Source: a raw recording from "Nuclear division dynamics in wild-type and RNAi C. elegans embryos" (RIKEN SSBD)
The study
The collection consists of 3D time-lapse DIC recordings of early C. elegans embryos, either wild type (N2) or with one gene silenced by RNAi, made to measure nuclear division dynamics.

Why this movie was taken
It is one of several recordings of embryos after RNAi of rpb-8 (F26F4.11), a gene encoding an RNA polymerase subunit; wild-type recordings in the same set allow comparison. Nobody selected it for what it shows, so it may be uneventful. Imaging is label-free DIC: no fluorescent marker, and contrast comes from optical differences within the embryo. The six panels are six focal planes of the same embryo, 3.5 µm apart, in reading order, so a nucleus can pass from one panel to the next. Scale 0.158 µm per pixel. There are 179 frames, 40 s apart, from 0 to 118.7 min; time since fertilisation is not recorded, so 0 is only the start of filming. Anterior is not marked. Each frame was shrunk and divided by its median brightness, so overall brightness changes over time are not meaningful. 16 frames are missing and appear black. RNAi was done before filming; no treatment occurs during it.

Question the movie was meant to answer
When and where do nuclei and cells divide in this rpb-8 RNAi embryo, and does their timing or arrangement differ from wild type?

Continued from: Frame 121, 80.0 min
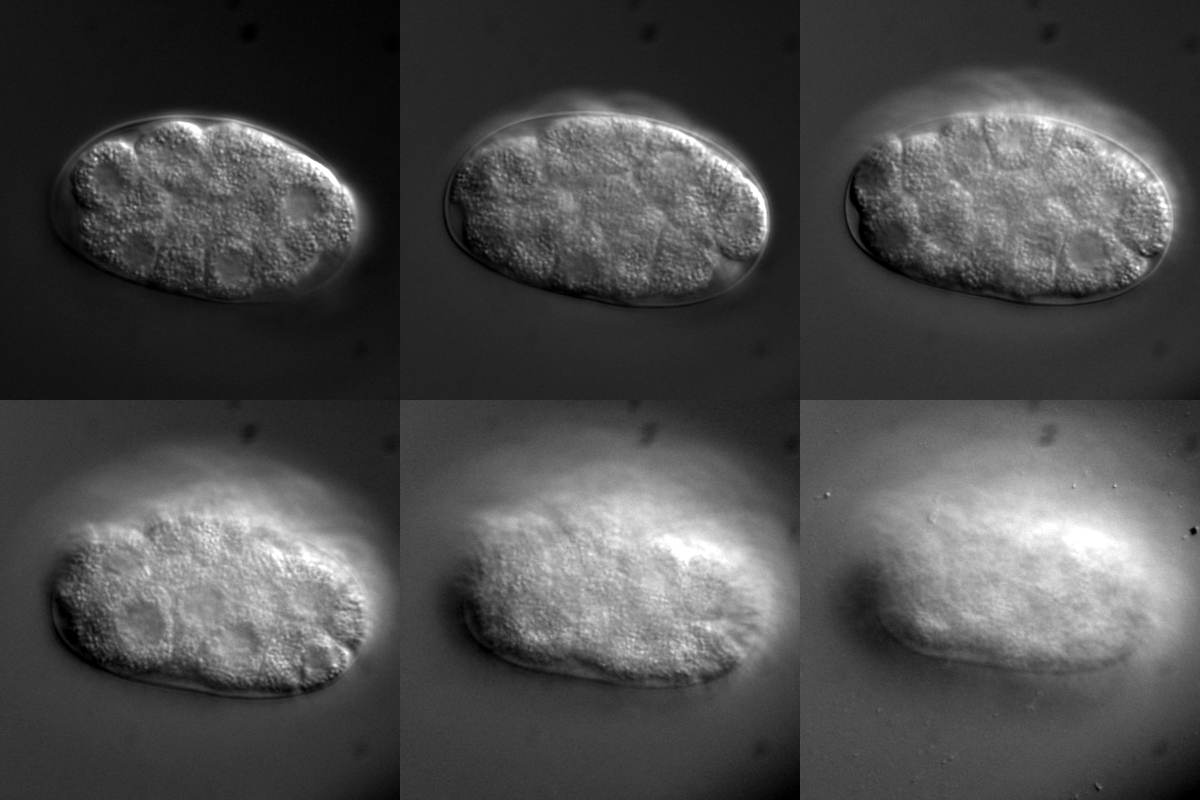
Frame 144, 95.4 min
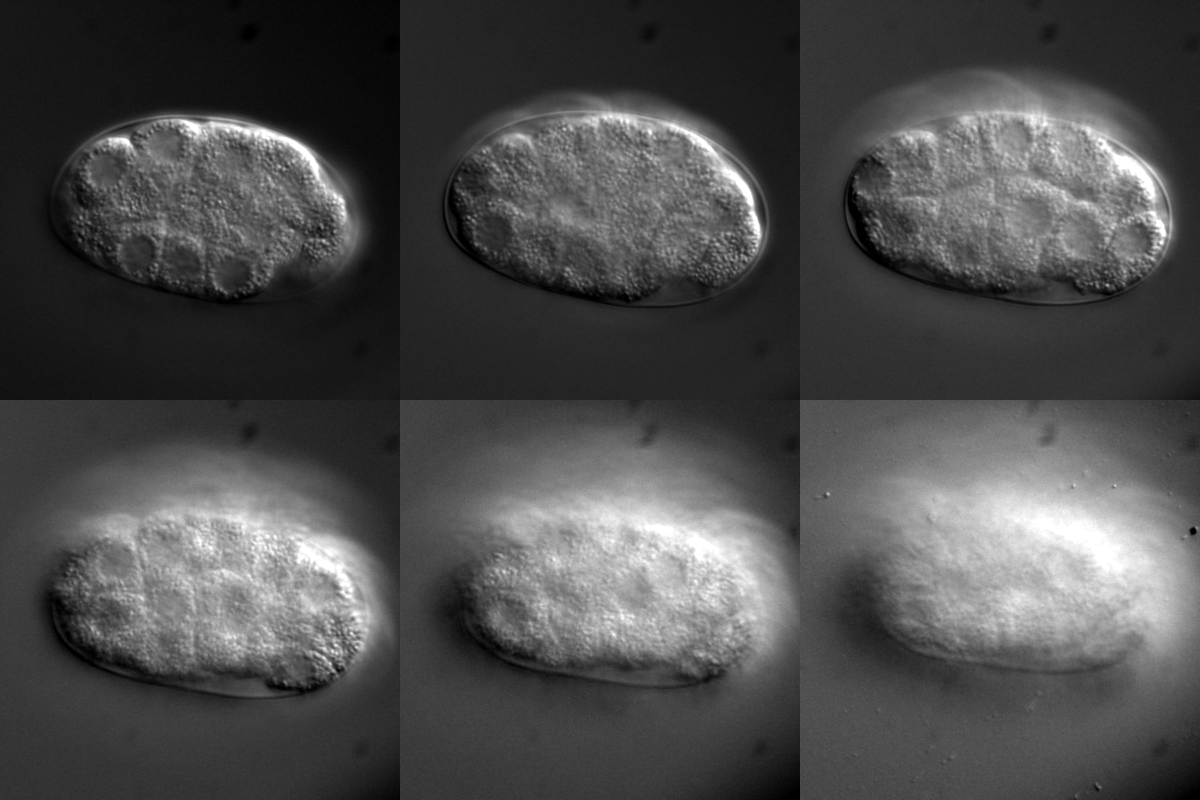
The two E daughters are sinking from the ventral surface while MS daughters divide around them, so gastrulation has probably begun. Ea's nucleus lay about 8 µm from the ventral eggshell at 86.7 min and about 14 µm from it at 95.4 min; Ep's has moved inward by only about 1 µm so far. A posterior-ventral indentation beneath them persists from 90.0 min across several planes. In wild type, Ea and Ep are the first cells to ingress (PMC4152275); here DIC cannot show the myosin or neighbour extensions that drive it, and some embryo rolling could contribute.

The large deep anterior-ventral nucleus lost definition between about 84.7 and 86.0 min, and a second one just behind it faded at about the same time; smaller nuclei re-formed there by 88.7–90.0 min. These are probably MSa and MSp, dividing about 20 min after MS. Ea and Ep kept smooth nuclei throughout, so they did not divide with the MS daughters, as they might had transcription failed.

Large, smooth AB-type nuclei persist along the anterior and dorsal sides and in a superficial ventral row, roughly 20 min after the last round began. The posterior-dorsal nucleus faded at about 94–95 min, suggesting that a probable C daughter is entering mitosis. The rpb-8 transcription test now leans toward normal zygotic control, though without a lineage marker.

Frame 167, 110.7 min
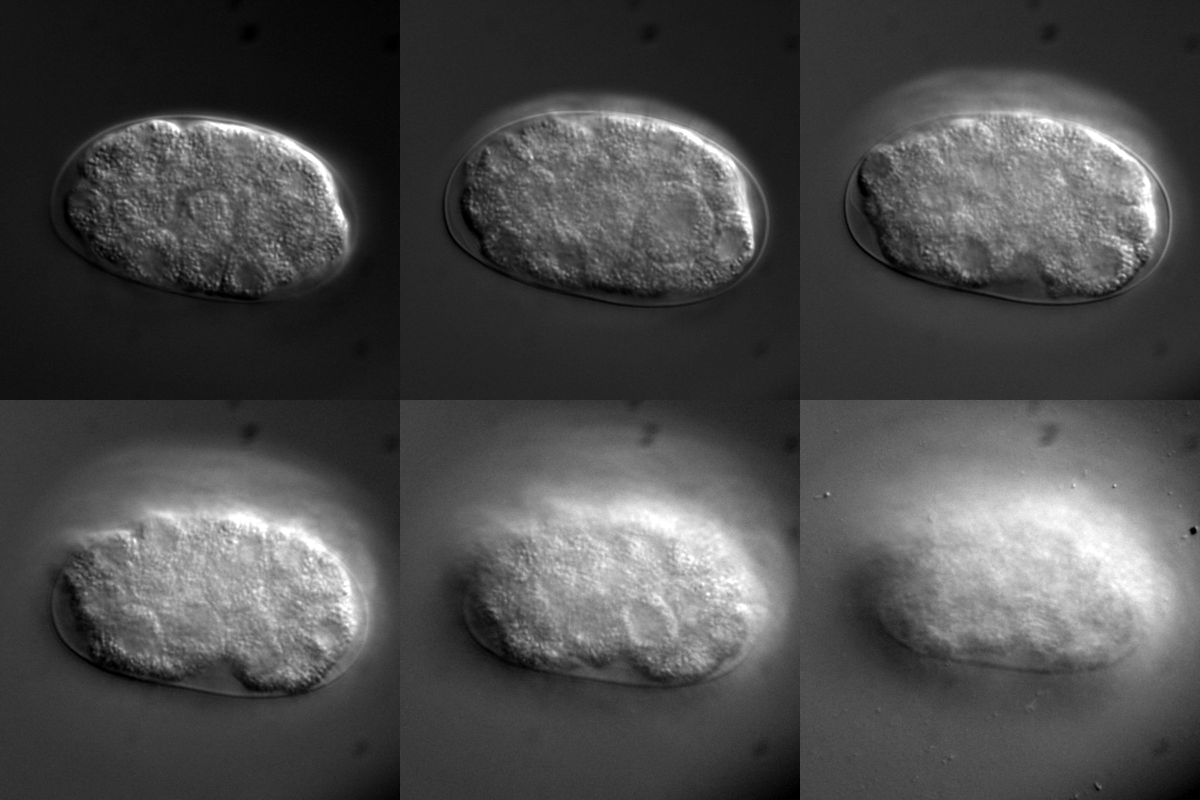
The E daughters, now internal, have outlasted another AB round, and the first has entered mitosis. The peripheral AB-type nuclei were still sharp at 98.0 min, faded by 100.7 min and were mostly gone by 102.7 min, leaving smaller cells in a scalloped surface. This comes about 26 min after the previous round, probably taking sixteen AB cells toward thirty-two. The superficial ventral row faded with this wave, supporting its AB origin. The anterior gap widened as the embryo compacted.

Two large nuclei side by side, Ea and Ep, stayed smooth through this wave. By about 104 min Ea's lay about 15 µm and Ep's about 11 µm from the ventral eggshell, and Ep showed a clear rounded outline. Ea's nucleus lost its smooth texture at about 109 min, roughly 43 min after E cleaved and 23 min after the MS daughters entered mitosis; Ep's is still present at 110.7 min. Wild-type E daughters cycle for about 42 min (PMC4152275), so this gut-specific delay, and probably some zygotic transcription behind it, survived rpb-8 RNAi.

The ventral notch beneath them remains well defined at 110.7 min. A posterior-ventral bulge at its edge, prominent from about 99 to 104 min, contained two cells with visible nuclei, probably P4 and a neighbour, so it was not simply one cell rounding for mitosis. A second large, smooth nucleus has become sharp deep in the posterior half; I cannot assign it.

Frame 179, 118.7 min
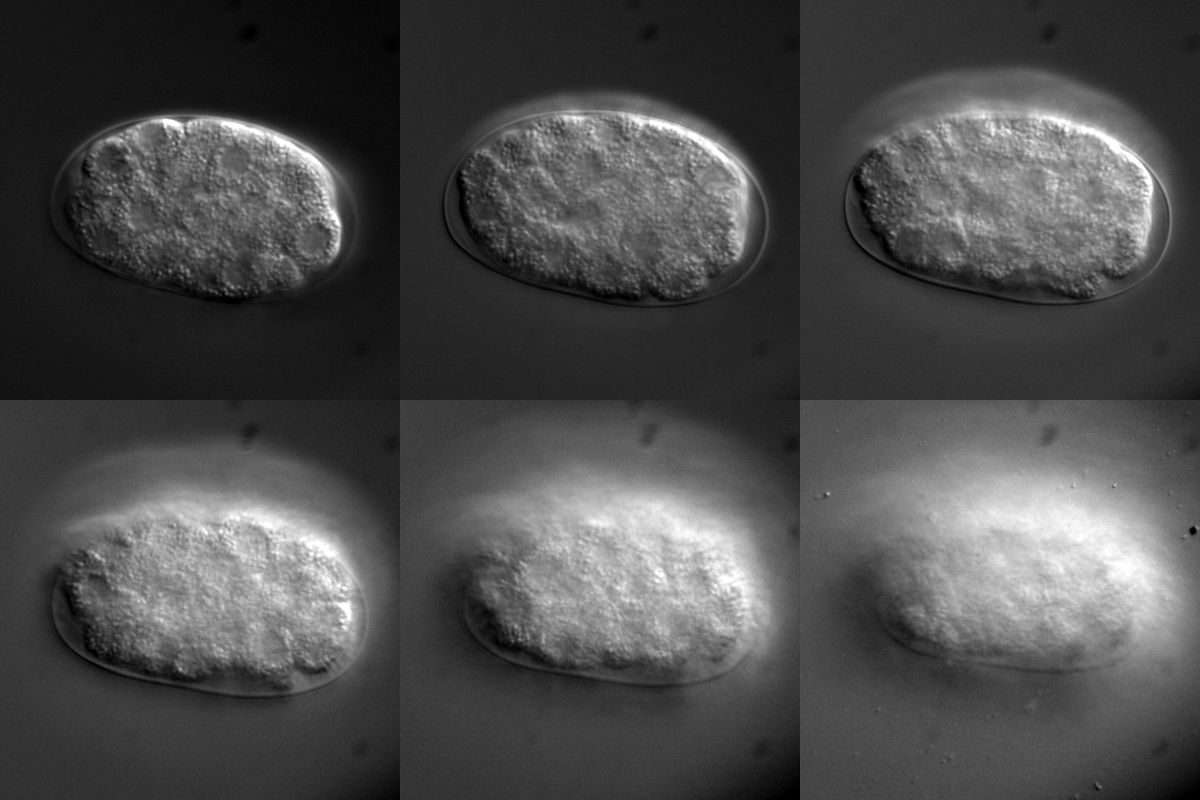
The second E daughter has entered mitosis, while the ventral surface closes. Ep's nucleus, sharp at 110.0 min, had lost its smooth texture by about 111–112 min, two to three minutes after Ea's and about 45 min after E cleaved. By 112.7–114.7 min smooth, rounded outlines stand in shallower planes near where Ea and Ep had been, which suggests that they are cleaving left–right, although I cannot confirm four gut cells. Their long cycle is the wild-type pattern, so some zygotic transcription probably survived rpb-8 RNAi. The other large nucleus, deep in the posterior half, also faded between about 111 and 114 min; it does not trace to Ea or Ep and may be an MS descendant.

The ventral notch shrank between 112.0 and 114.7 min and was nearly gone by 116.0 min. In wild type, neighbours extend over the internalized E cells and seal the surface (PMC3583717), and here the gap closed after both E nuclei had moved inward; compaction may have helped. Peripheral cells, probably AB-derived, show smooth nuclei in the shallowest plane by 118.7 min, including one near each pole, so they have rebuilt nuclei after mitosis.

Recording ends with division order, early timing and the first gut-cell movements broadly wild-type-like, but neither complete RPB-8 depletion nor normal later development is shown.

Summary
The early *C. elegans* embryo cleaves using maternal products, while cell polarity, spindle pulling and cell contacts set each cell's size, orientation and timing. After a deep pseudocleavage furrow relaxed, the pronuclei met at 4.7–6.0 min, moved toward mid-cell, and the zygote divided unequally from about 13 min. AB furrowed near 27.3 min and P1 about 2 min later. AB's tilted division and P1's lengthwise one formed a diamond of four cells by 32 min. The AB daughters entered mitosis at 38.7–40 min, EMS divided at 44–46.7 min, and P2 began furrowing by 49.3 min. Later AB rounds began near 55, 74 and 100 min, so cycles lengthened from about 14 to 16, 19 and 26 min. E cleaved at about 66 min, with MS probably alongside, C probably by about 70 min and P3 probably by 78 min. The MS daughters probably entered mitosis at 85–86 min, whereas the E daughters moved inward from the ventral surface and waited until about 109–111 min. Cells rounded in mitosis and compacted afterwards, probably as cortical tension and adhesion rebalanced. By 118.7 min, small peripheral cells had rebuilt their nuclei.

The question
The movie answers much of it. Division order is clear to eight cells: zygote (12.7–15.3 min), AB then P1 (27.3–30.0), ABa with ABp (38.7–42.0, furrows not resolved), EMS (44.0–46.7) and P2 (48.7–50.7). E (66.0) and probably C (about 69) and P3 (76.7–78.0) follow in the expected order. Spindle axes, unequal divisions and the diamond arrangement match known wild-type development. Three wild-type recordings of the set, sampled every 4 min, bracket the 14 min found here between the first furrow and AB's, so no large early delay is apparent, but a difference of a few minutes would be missed. The E daughters' cycle, about 43–45 min, is close to the published wild-type 42 min (PMC4152275). After about 63 min, crowding still prevents a complete AB and MS lineage. A normal early pattern could reflect stored maternal products or weak RPB-8 depletion, so it does not show that RPB-8 is dispensable.

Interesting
1. Two neighbouring nuclei can be followed from E's cleavage at 66 min, through the MS and two AB mitoses, until they lost their outlines at about 109 and 111 min. Published wild-type E daughters divide about 19 min after the MS daughters, and only 10 min after without the cell-cycle inhibitor WEE-1.1 (PMC4152275); here mitotic entry lagged by roughly 23–25 min. Some zygotic transcription therefore probably survived. Confidence is moderate because no lineage marker was used; histone-GFP tracing, an END-3 reporter and RPB-8 measurement would test it.

2. The Ea nucleus moved from about 8 to 15 µm from the ventral eggshell between 87 and 104 min, Ep's from about 8 to 11 µm, while a ventral notch lay beneath them; the notch closed by 116 min. This fits gastrulation. A wild-type recording shows a similar posterior-ventral notch about 80–92 min after its first furrow, comparable to 77–101 min here. Rolling or compaction could contribute; membrane and NMY-2 markers would show whether neighbours sealed over the E cells.

3. The pseudocleavage furrow nearly pinched the zygote at 1.3–6.0 min, then relaxed. The one wild-type recording examined that covers this stage shows a shallower furrow, but it was sampled every 4 min, so its deepest moment may have been missed. Measuring furrow depth and NMY-2 flow in matched wild-type and rpb-8 RNAi embryos would tell whether RNAi contributes.

